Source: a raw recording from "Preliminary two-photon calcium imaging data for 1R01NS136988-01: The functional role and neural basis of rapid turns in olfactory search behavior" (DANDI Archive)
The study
The authors image GLNO neurons, which relay self-motion information through the paired noduli of the fly's central complex to the EPG compass neurons that track heading. Across many tethered flying flies they present mechanical or visual stimuli simulating rotation at different speeds, to ask how mechanosensation contributes to estimating self-rotation during rapid flight turns (saccades).

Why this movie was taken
It is one of the visual yaw motion sessions, in a 3-day-old female Drosophila (UAS-GCaMP7f; UAS-tdTomato x R76E11-Gal4). Left panel: GCaMP7f, brighter with calcium. Right panel: tdTomato, an activity-independent reference, same field. The file's channel labels appear swapped, so channels were assigned from their dynamics. The two noduli lie one above the other; which is the fly's left is not stated. The clip is a 59.69 s excerpt (raw frames 1527-2468 of 3104, about 15.7 Hz), 6 raw frames averaged per movie frame (about 0.38 s), background-subtracted and smoothed, with fixed contrast set separately per panel. No motion or bleaching correction was added. Stimulus times, wing movements and scale are not given.

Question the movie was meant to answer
Does GLNO calcium signal in the two noduli change during visual yaw motion in flight and, if so, how do the two sides compare, relative to the tdTomato reference?

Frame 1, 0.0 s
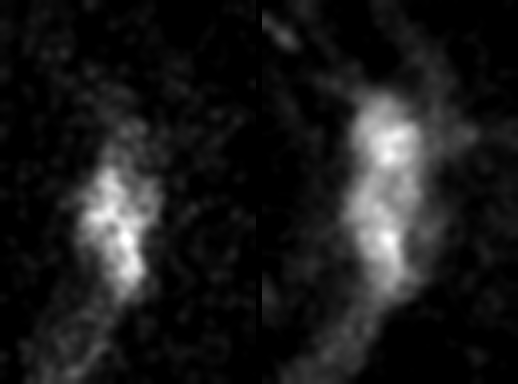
The GLNO neurons gather signals in the lateral accessory lobe and gall and send axons into the noduli, the paired neuropils of the central complex. In the connectome, their main partners there are the PEN neurons, which, in other work, push the EPG heading bump around its ring when the fly turns. A difference between the two noduli can therefore signal turn direction and speed. This session tests whether visual yaw motion alone, with the tethered body unable to rotate, drives that difference.

The terminals fill both noduli, as tdTomato shows: two similarly bright, touching domains, one above the other, with a fainter neurite tract leaving the lower end. Calcium does not follow this distribution. GCaMP7f is strong in the lower nodulus and up to the border between the two, but weak in the upper one, although the upper terminals hold plenty of tdTomato. The pair is thus already unbalanced as the excerpt opens, with the lower side probably more active.

One frame cannot show whether this is a response to rotation, a resting bias, or unequal GCaMP expression. The excerpt starts mid-recording and stimulus times are unknown. Reversal of the imbalance, with tdTomato steady, would point to activity.

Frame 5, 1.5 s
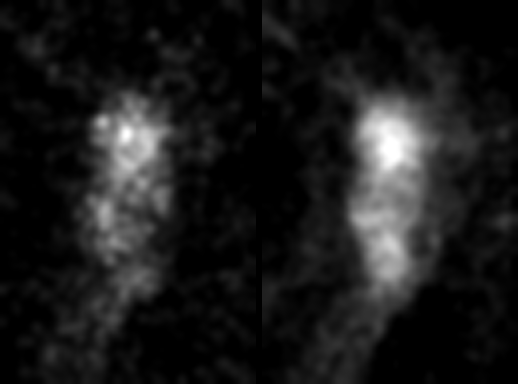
The balance between the two noduli reverses, and the lower side falls before the upper one is recruited. Calcium first drops in the lower GLNO terminals: GCaMP7f there halves over the first 0.8 s, leaving both noduli weak. The lower side then rebounds partly, leading again at 1.1 s, before the upper terminals rise and by 1.5 s are the brighter pair member. The drive to one side therefore appears to fade before the other is recruited, rather than one rising as the other falls, although the brief rebound suggests that the lower drive stuttered rather than simply stopped.

The fall probably reflects reduced firing, with calcium being cleared and GCaMP7f unbinding over a few hundred milliseconds. A fixed difference in GCaMP expression can no longer explain the opening imbalance by itself. tdTomato falls by about a tenth in the lower nodulus with the early drop and rises by about a seventh in the upper one at 1.5 s, while the lower then barely changes. Each small change follows GCaMP7f in the same nodulus, which fits a little GCaMP7f light leaking into the reference better than a focus shift. Whether a change in visual rotation or a turn attempt caused the reversal is unknown.

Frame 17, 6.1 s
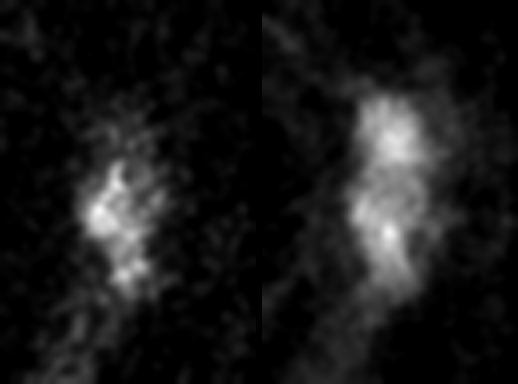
The GLNO pair completes the swing to the upper nodulus, then returns gradually to the lower. Calcium in the upper terminals climbs to a peak at about 2.3 s and is still high at 3.1 s, while the lower terminals dim below their 1.5 s level. The upper side then drops steeply by 3.8 s but keeps a moderate lead, with a small recovery to 4.6 s. The lower terminals are already climbing by then, draw level at about 5.0 s and dominate at 6.1 s as the upper fades further.

This second handover takes about 2 s and the two signals overlap, unlike the first. The new drive therefore probably builds while some drive, or calcium, remains on the old side. The quieter side's extra dimming during the upper peak hints at opponent inhibition, though continued clearance of calcium would also fit. Alternating visual rotation could produce this sequence, as could the fly's own alternating turn attempts; within this recording, without stimulus or wing records, they cannot be separated.

tdTomato rises by nearly a fifth in the upper nodulus at its peak and falls back as GCaMP7f does. That is far less than the near-threefold GCaMP7f rise and is probably leak of GCaMP7f light, so the swing is activity.

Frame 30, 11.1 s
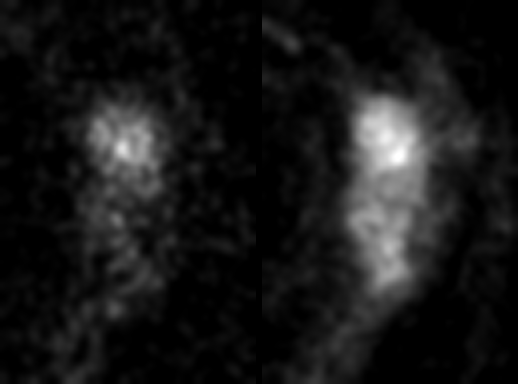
The GLNO pair returns to a weak, nearly balanced state twice, and only the second time does the active side switch. Calcium in the lower terminals peaks at about 6.5 s and fades until both noduli are weak at 7.7 s. The lower side is then recruited again from 8.0 s and is strong through 9.6 s. It collapses within about 0.8 s, and by 11.1 s the upper terminals dominate.

The weak state is therefore probably a baseline from which either side can be driven. The repeat on the lower side argues against strict alternation or a rebound that always favours the opposite nodulus. Separate turn signals of varying direction fit better, whether from visual rotation or the fly's own turn attempts.

tdTomato in the lower nodulus dips and recovers by about a tenth while GCaMP7f halves and doubles. The reference therefore follows activity slightly, as leaked GCaMP7f light would, and the fall, return and final switch are calcium changes.

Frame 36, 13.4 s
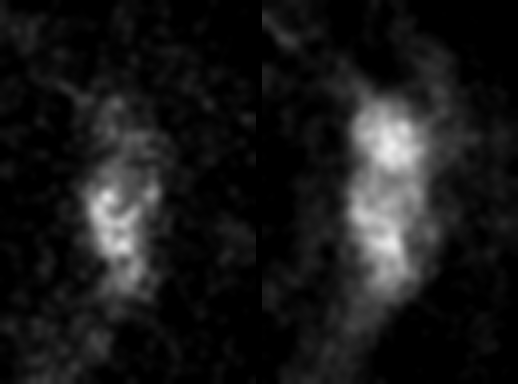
The GLNO pair completes another bout on the upper side, then hands over to the lower with no pause. Calcium in the upper terminals climbs to a peak at about 11.9–12.2 s while the lower terminals stay weak. The upper side then declines from 12.6 s. At 13.0 s the two noduli are equally and moderately active, the lower one already well above its resting level, and by 13.4 s the lower dominates.

The balanced moment is thus a crossing rather than a rest, unlike the weak states near 7.7 and 10.5 s. Calcium lingering in the upper terminals overlaps the new drive, so a quiet interval is not required between turn signals. The variable gap suggests a flexible schedule, either a varied visual stimulus or the fly's own turn attempts.

tdTomato stays brighter in the upper nodulus throughout. It declines there by about a seventh as GCaMP7f falls to less than a third, and rises slightly in the lower as that side is recruited. These small same-side changes are probably leaked GCaMP7f light, so calcium accounts for the swing.

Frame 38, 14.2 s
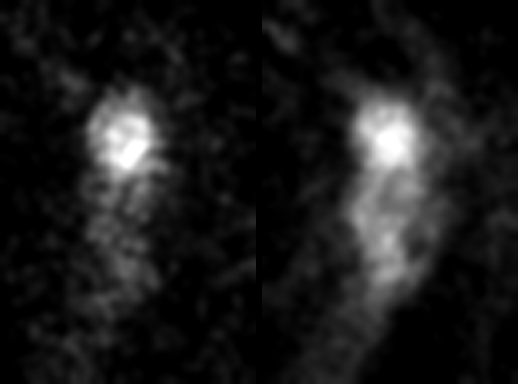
The GLNO pair swings back to the upper nodulus within about 0.8 s, so the lower side's bout is much briefer than its earlier ones. At 13.8 s calcium is moderate and similar in both noduli: the upper terminals are already rising as the lower ones fall. By 14.2 s the upper terminals are strongly active and the lower ones weak.

No weak, balanced state appears between the two, which extends the near-continuous handover seen just before. The new drive probably arrives while calcium from the old one is still clearing, although averaging over 0.38 s could blend a faster switch. Linked excitation of one side and inhibition of the other would fit, as would two separate inputs that overlap. A short lower bout between two upper ones could be a brief reversal of visual motion or a rapid turn attempt by the fly.

tdTomato rises by about a sixth in the upper nodulus and falls by about as much in the lower, while GCaMP7f more than triples and halves. The reference follows each side's calcium, as leaked GCaMP7f light would, so a focus shift is not needed to explain the contrast.

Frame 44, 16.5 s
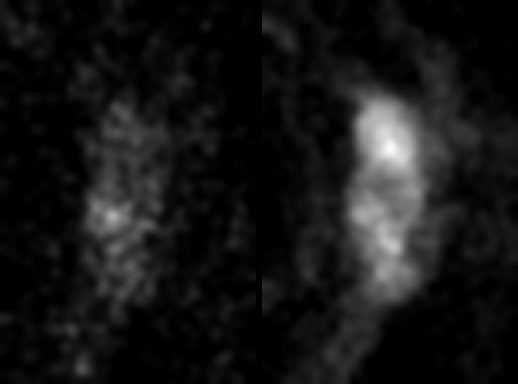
The GLNO pair leaves its upper-side bout and settles back into the weak, nearly balanced state. Calcium in the upper terminals stays well above the lower through 15.3 s, with one dimmer frame at 14.9 s that is too brief to call a separate event. It then falls in steps at 15.7, 16.1 and 16.5 s, which probably reflects drive being withdrawn while calcium clears and GCaMP7f unbinds.

The lower terminals recover slightly as the upper ones fall, around 15.7–16.1 s, but are not strongly recruited; by 16.5 s they are only marginally ahead. Loss of drive to one nodulus therefore does not by itself switch the other on. The small recovery could be release from opponent inhibition, or a weak new input to the lower side.

tdTomato remains clear in both noduli and dims only modestly in the upper one by 16.5 s, far less than GCaMP7f, so the drop is mainly a fall in activity. Whether visual motion stopped or a turn attempt ended remains unknown.

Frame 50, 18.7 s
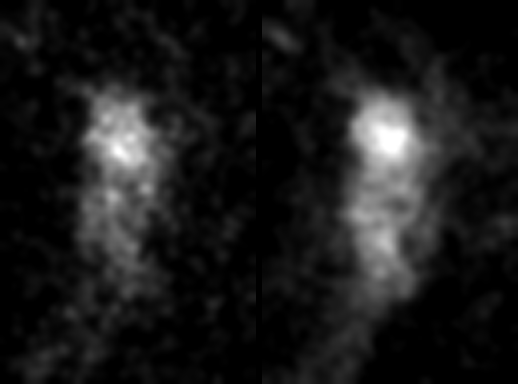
The GLNO pair rests in its weak, balanced state until about 17.2 s, then recruits the upper nodulus again. Calcium in the upper terminals rises at 17.6 s and is strong by 18.0 s. The slight lower-side lead at 16.5 s therefore did not develop into a bout. The lower side did the same around 8 s, so either nodulus can be driven twice in a row from baseline, as separate turn signals would predict.

The lower terminals dip below their resting level at 18.0 s, just as the upper side surges. Because the dip starts from baseline rather than from a decaying bout, it favours opponent inhibition over simple loss of excitation, though it is brief. By 18.7 s the lower side has recovered to a moderate level while the upper stays high, so any such opposition is incomplete; this could also be the start of another handover.

tdTomato rises by less than a tenth in the upper nodulus and falls slightly in the lower, as leaked GCaMP7f light would predict. The brain is displaced slightly at 18.0 s, but tdTomato in the lower nodulus barely changes, so movement does not explain the dip.

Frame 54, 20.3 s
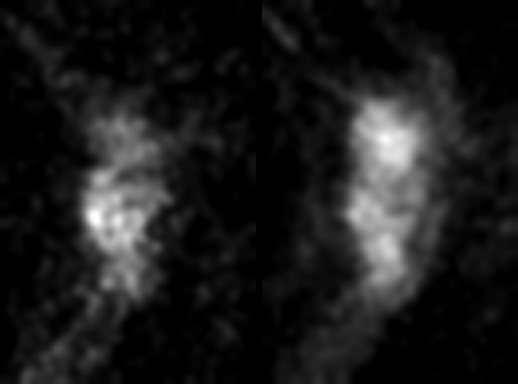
The GLNO pair passes from the upper nodulus to the lower through a shared, moderately active state, unlike the weak one seen earlier. Calcium in the upper terminals falls from its 18.7 s level by 19.1 s as the lower side rises, and the two stay close through 19.9 s, with the upper slightly ahead again at the end. Within the next 0.4 s the upper terminals dim sharply and the lower ones become dominant.

Calcium left over from the upper bout should have kept declining over that 0.8 s plateau, so both sides probably received some drive. This weakens my case for strong opponent inhibition from the dip at 18.0 s, although rapid alternation blurred by averaging and GCaMP7f kinetics could also look like co-activity. Weak or conflicting turn signals that then resolve toward one side would fit.

tdTomato changes by less than a tenth in either nodulus during the final switch, always in the direction of that side's GCaMP7f, so the switch is activity with a little GCaMP7f light leaking into the reference.

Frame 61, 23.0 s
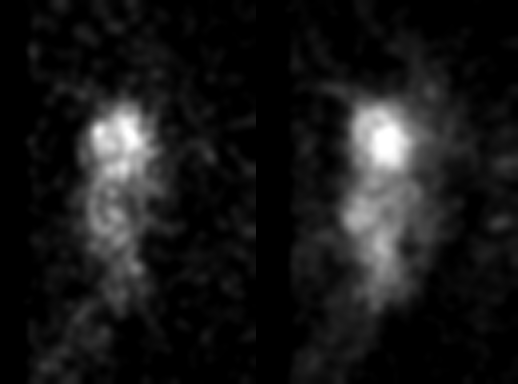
The GLNO pair holds a lower-side bout for about a second, lets it lapse to the weak state, then recruits the upper nodulus abruptly. Calcium in the lower terminals stays high through 21.4 s, has fallen well by 22.2 s, and is close to the upper level at 22.6 s. By 23.0 s the upper terminals are strongly active. The lower drive therefore probably ended before the upper one began, as in the first reversal.

The lower terminals do not dip as the upper side surges, so opponent inhibition again looks weak or inconsistent.

tdTomato in the lower nodulus falls by about a seventh while GCaMP7f there nearly halves, and it does not dim further at 23.0 s. In the upper nodulus it brightens then by no more than leaked GCaMP7f light predicts, so focus need not inflate the burst. The imaged field does jump sideways, beginning by 22.6 s, before the upper terminals rise, and it had also moved slightly during the lower bout. The brain may shift when the fly attempts a turn, whether spontaneously or in response to visual motion, but movement is not tied to the upper side alone.

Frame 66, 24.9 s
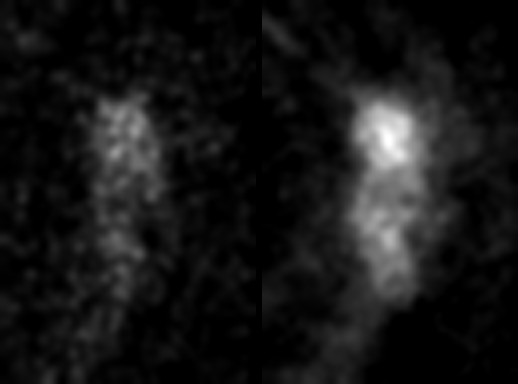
The GLNO pair's upper-side burst is interrupted by a brief lower-side one, after which the upper side regains the lead. By 23.3 s calcium in the upper terminals has fallen to about half while the lower terminals have risen to lead. That lead is gone by 23.7 s, and at 24.1 s the upper terminals have recovered to twice the lower level. Both then weaken by 24.5–24.9 s, but the upper side stays moderately active and about twice as bright as the lower, so the pair has not returned to balance.

The lower burst therefore looks like a short interruption, lasting roughly 0.4 s, within a longer upper-side episode that wanes gradually. Opposite signals within less than a second probably reflect short drives, such as a rapid turn attempt and its reversal or a quick change in visual motion; GCaMP7f decay and averaging would blur them.

tdTomato rises by about a tenth in the lower nodulus at 23.3 s and falls slightly in the upper one, with the same sign as each side's GCaMP7f, and it stays strong in both noduli as GCaMP7f fades. The final weakening is a real loss of activity.

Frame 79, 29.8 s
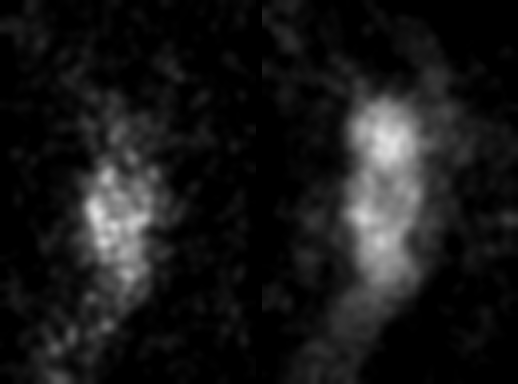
The GLNO pair runs through another cycle: a modest lower-side bout, a direct swing to a strong upper bout, then a sustained swing back to the lower nodulus. Calcium in the lower terminals leads from 25.3 to 26.0 s. By 26.4 s the upper terminals are already rising as the lower ones fall, and by 26.8 s they are strongly active, with no weak rest between. They hold through 27.5 s, have partly faded by 28.3 s, and are overtaken by 28.7 s by the lower ones, which stay dominant at 29.8 s.

The upper terminals' GCaMP7f doubles between 24.9 and 27.5 s while tdTomato there changes by less than a tenth, so focus cannot explain this burst. The lower terminals dim below their 26.4 s level at its height and recover as it wanes, which again hints at opponent inhibition, though clearance of calcium from the preceding lower bout would also fit.

GCaMP7f along the neurite tract is at its lowest during the upper bout and about twice as strong at 29.8 s, so the tract probably holds axons feeding the lower terminals. The slight tdTomato gain there is much smaller and could be leaked GCaMP7f light.

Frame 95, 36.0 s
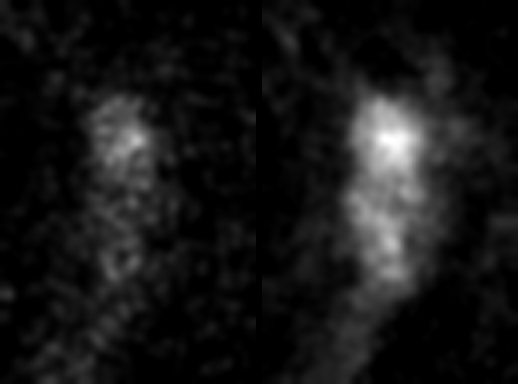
The GLNO pair holds its longest bout yet on the lower nodulus, then lets it lapse and tips modestly toward the upper. The lower terminals lead throughout from 29.8 to 34.8 s, but their calcium waxes and wanes: it sags by about a third at 30.2–30.6 s and again at 32.1–32.5 s, recovering each time within 0.4 s, and is strongest at 32.9–34.4 s. The drive therefore shows no sign of adapting and probably arrives in pulses. A rapid turn lasts a fraction of a second, so several seconds of one-sided activity fit continued visual rotation of varying speed, a sustained turn attempt, or repeated short drives to the same side.

The lower side falls steeply after 34.4 s while the upper is still weak, and both are near rest at 35.2–35.6 s; by 36.0 s the upper leads at a low to moderate level. Even a long bout therefore ends without a strong rebound on the other side.

tdTomato changes by only a few percent during the sags, so they are activity. Tract GCaMP7f falls by about a third as the lower terminals quiet, leaving a faint baseline, which supports its link with that nodulus.

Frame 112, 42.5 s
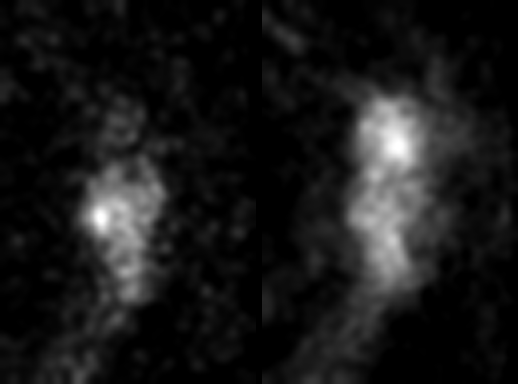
The GLNO pair keeps its modest upper-side lead, steps it up into a sustained bout, then swings fully to the lower nodulus. Calcium in the upper terminals is low to moderate from 36.0 to 37.5 s, but remains nearly twice the lower level at 37.1 s. It jumps by 37.9 s and grows to a peak at 39.4–40.6 s, so longer bouts are not confined to the lower side. A two-stage rise would fit a turn signal that strengthens, as faster visual rotation or a growing turn attempt in one direction might give. By 41.3 s the upper side has partly faded as the lower begins to recover, and by 42.1 s the lower dominates.

The lower terminals stay at their lowest levels throughout the upper bout, which fits opponent inhibition or simple absence of drive. Calcium is most intense at one edge of the lower nodulus at 42.1–42.5 s, possibly a strongly driven subset of terminals.

tdTomato in the upper nodulus rises by about a fifth at the peak and falls back with GCaMP7f, as leaked GCaMP7f light would make it; GCaMP7f itself changes more than fourfold, so both swings are activity. GCaMP7f along the tract doubles from the upper bout to 42.5 s, supporting its link with the lower side.

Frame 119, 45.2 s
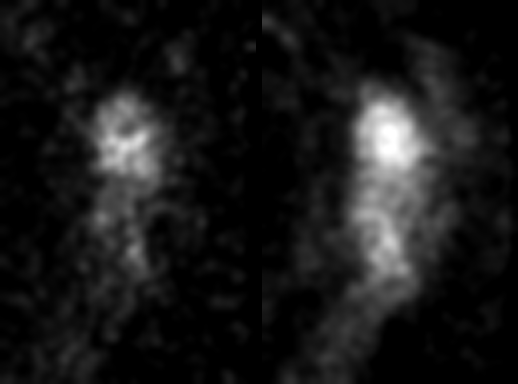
The GLNO pair ends its lower-side bout gradually, rests briefly in weak balance, then recruits the upper nodulus abruptly. The lower terminals stay ahead through 43.6 s, though their calcium dips at 42.9 s and rebounds at 43.2 s, so the drive may come in pulses. They are weak by 44.4 s and level with the upper ones at 44.8 s. Within the next 0.4 s the upper terminals become strongly active, so the lower drive probably lapsed before a separate, opposite turn signal arrived. A similarly abrupt upper burst occurs at the matching session time in another fly recorded during visual yaw, which suggests a shared visual event rather than a spontaneous turn. The lower terminals show no clear further dip, giving no support to opponent inhibition here.

The intense edge of the lower nodulus reappears at 43.2 s, which strengthens the case for a strongly driven subset of terminals. Tract GCaMP7f fades along with the lower side, again linking the two.

tdTomato falls by less than a tenth while the lower side quiets and does not dim further at 45.2 s. It brightens in the upper nodulus then by somewhat more than usual for that calcium level, so some focus change may add to the burst, but GCaMP7f doubles.

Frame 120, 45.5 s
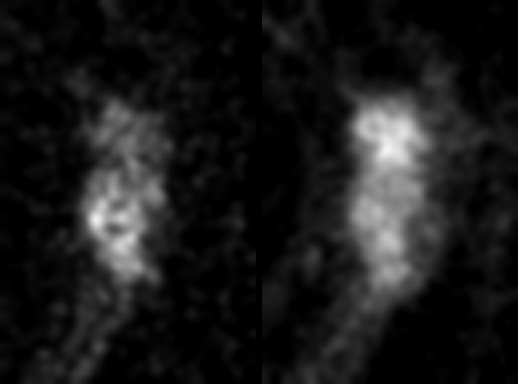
The GLNO pair reverses within a single 0.38 s step: the upper nodulus loses its burst and the lower one takes over. Calcium in the upper terminals falls to roughly 60% but stays above its weak-state level, while the lower terminals go from weak to strongly active. The new drive therefore probably arrived before the old calcium had cleared. An abrupt upper burst was also followed at once by a lower rise at 23.0–23.3 s, so such quick pairs recur; a rapid turn attempt and its reversal or a quick flip in visual motion would fit.

The intense edge of the lower nodulus returns, supporting a strongly driven subset of terminals. GCaMP7f is also clearer along the tract while tdTomato there is not brighter, strengthening its link with the lower side.

tdTomato falls by about a tenth in the upper nodulus and rises by less than that in the lower, each with the sign of its own side's GCaMP7f. Leaked GCaMP7f light probably explains most of this, and the far larger GCaMP7f change reverses which side leads.

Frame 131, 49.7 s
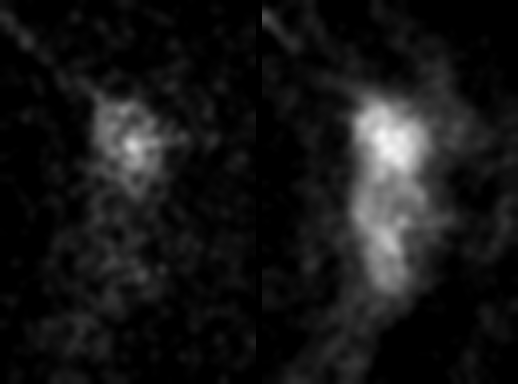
The GLNO pair sustains the lower-side bout for about 2 s, lets it collapse, then moderately recruits the upper nodulus. Calcium in the lower terminals reaches a plateau at about 46.3–47.1 s while the upper ones fade, then drops steeply between 47.4 and 48.2 s, leaving both weak. The upper side leads by 48.6 s and still does at 49.7 s. Continued visual rotation or a sustained turn attempt fits this lower bout better than the fraction-of-a-second event at 23.3 s.

The intense lower edge persists from 45.5 to 47.4 s, making a strongly driven subset of terminals more likely. At 49.7 s GCaMP7f lights a fine neurite reaching the upper nodulus from the side opposite the lower tract, which is faint, so each nodulus probably has its own input axons. That agrees with the anatomy: each GLNO cell runs from the gall and accessory lobe to the nodulus on its own side of the brain (PMC6283239).

tdTomato in the lower nodulus falls by about a tenth during the collapse while GCaMP7f more than halves, so the collapse is activity, with a little leaked GCaMP7f light following it.

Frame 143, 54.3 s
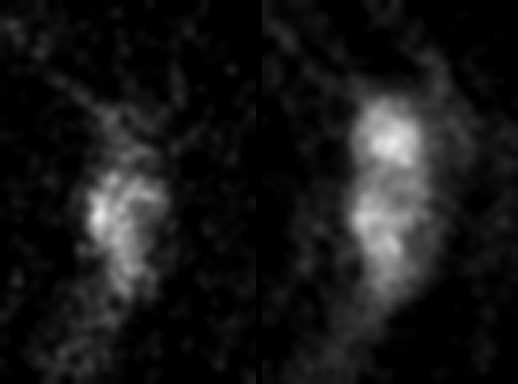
The GLNO pair builds its modest upper-side lead into a sustained bout, then hands over to the lower nodulus. Calcium in the upper terminals is strong from 50.5 to 53.2 s, so the upper side, like the lower, can hold activity for seconds. Prolonged visual rotation or a sustained turn attempt would fit. It is interrupted only at 52.4 s, when the upper terminals dip and the lower ones rise for a single moment, perhaps a brief opposite signal.

The upper side fades steeply by 53.6 s, both noduli are weak and balanced at 53.9 s, and by 54.3 s the lower terminals are strongly recruited. tdTomato falls in the upper nodulus and rises in the lower by about a sixth each across the handover, following each side's calcium as leaked GCaMP7f light would, so the switch is activity.

The lower nodulus is again brightest at one edge. tdTomato is somewhat brighter there too, but leaked GCaMP7f light can contribute to that, so a strongly driven or more GCaMP-rich subset remains possible. The fine neurite near the upper nodulus is bright during its bout and dims by about half once those terminals quiet, which supports its assignment to that side.

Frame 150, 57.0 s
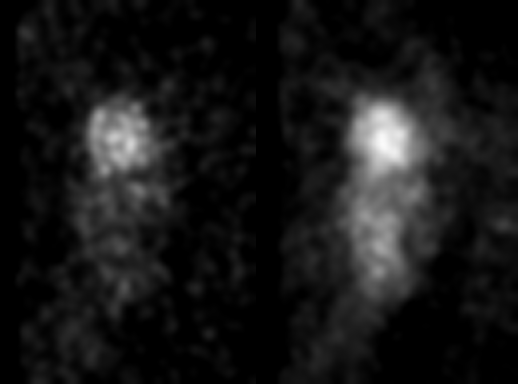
The GLNO pair holds its lower-side bout for about another second, lapses to the weak state, then recruits the upper nodulus abruptly. Calcium in the lower terminals stays high through 55.1 s, has fallen steeply by 55.9 s and remains low through 56.6 s. Within the next 0.4 s the upper terminals become strongly active. The lower drive therefore probably ended before a separate, opposite turn signal arrived, as around 23 and 45 s. The lower terminals dim only slightly during the upper surge, giving opponent inhibition little support.

tdTomato falls by about a tenth during the lower side's collapse, against a near-halving of GCaMP7f, so that is a loss of activity. At 57.0 s it brightens in the upper nodulus by no more than leaked GCaMP7f light predicts, so focus need not inflate the burst; its dip in the lower is a little larger than expected. The imaged field also shifts sideways, as it did around 23 s, suggesting that the brain moved. Movement accompanying an abrupt upper burst would fit a turn attempt, spontaneous or visually driven, but the burst at 45 s came without such a jump, so wing records are needed.

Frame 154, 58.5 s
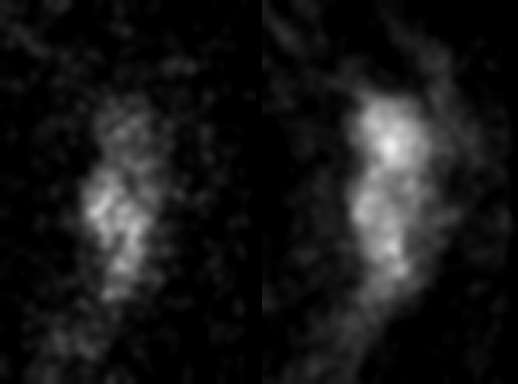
The GLNO pair holds the upper-side burst for about a second, then reverses directly to the lower nodulus. Calcium in the upper terminals climbs further to a peak at 57.4 s and is still strong at 57.8 s, with the lower terminals weak. Within the next 0.4 s the upper side loses most of its signal and the lower takes a clear lead, which widens by 58.5 s as the upper fades further. With no weak state resolved between them, the new drive probably arrived just as the old one ended; opponent inhibition could sharpen this exchange, but two timed inputs would fit equally well.

tdTomato changes far less than GCaMP7f at the switch, and with the same sign on each side, so the switch is activity plus a little leaked GCaMP7f light; a small focus change could add to the upper dimming at 58.5 s. The field's margin returns by 57.4 s while upper calcium still rises, so the brief shift at 57.0 s did not create the burst. The bright upper core coincides with dense tdTomato, so it need not mark a specially driven subset.

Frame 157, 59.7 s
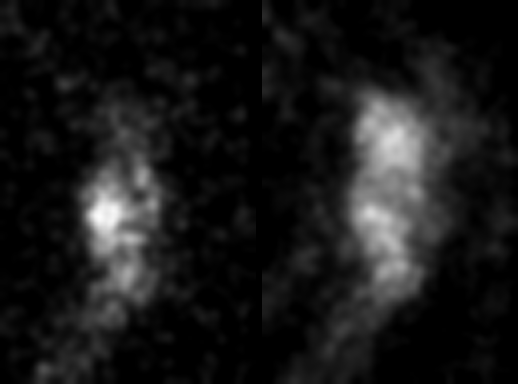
The GLNO pair consolidates its final lower-side bout, which is still running as the excerpt ends. Calcium in the lower terminals builds through 58.9 s and is broadly strong at 59.3 s, then roughly levels off, while the upper terminals fade to near their weak-state level. The upper fade is probably calcium clearing after drive was withdrawn, though continued inhibition would look the same.

tdTomato stays brighter in the upper nodulus and changes little, so this is a real imbalance in activity. By 59.7 s GCaMP7f is concentrated at the lower nodulus's familiar edge. Once the small GCaMP7f leak is allowed for, tdTomato averaged over the excerpt is no denser there than in neighbouring terminals, so stronger drive, or more GCaMP7f, is likelier than terminal density. GCaMP7f along the tract again accompanies lower-side activity, clearest at 59.3 s.

Across the excerpt, the two noduli change mostly in opposite directions, with shared weak states and occasional co-activity. That fits a signed turn signal. The lead changes sides at similar session times in other flies recorded during visual yaw, but not in one given mechanical stimuli, so a shared visual sequence probably drives much of it. Whether the signal is visual or comes from turn attempts the motion evokes still needs stimulus and wing records.

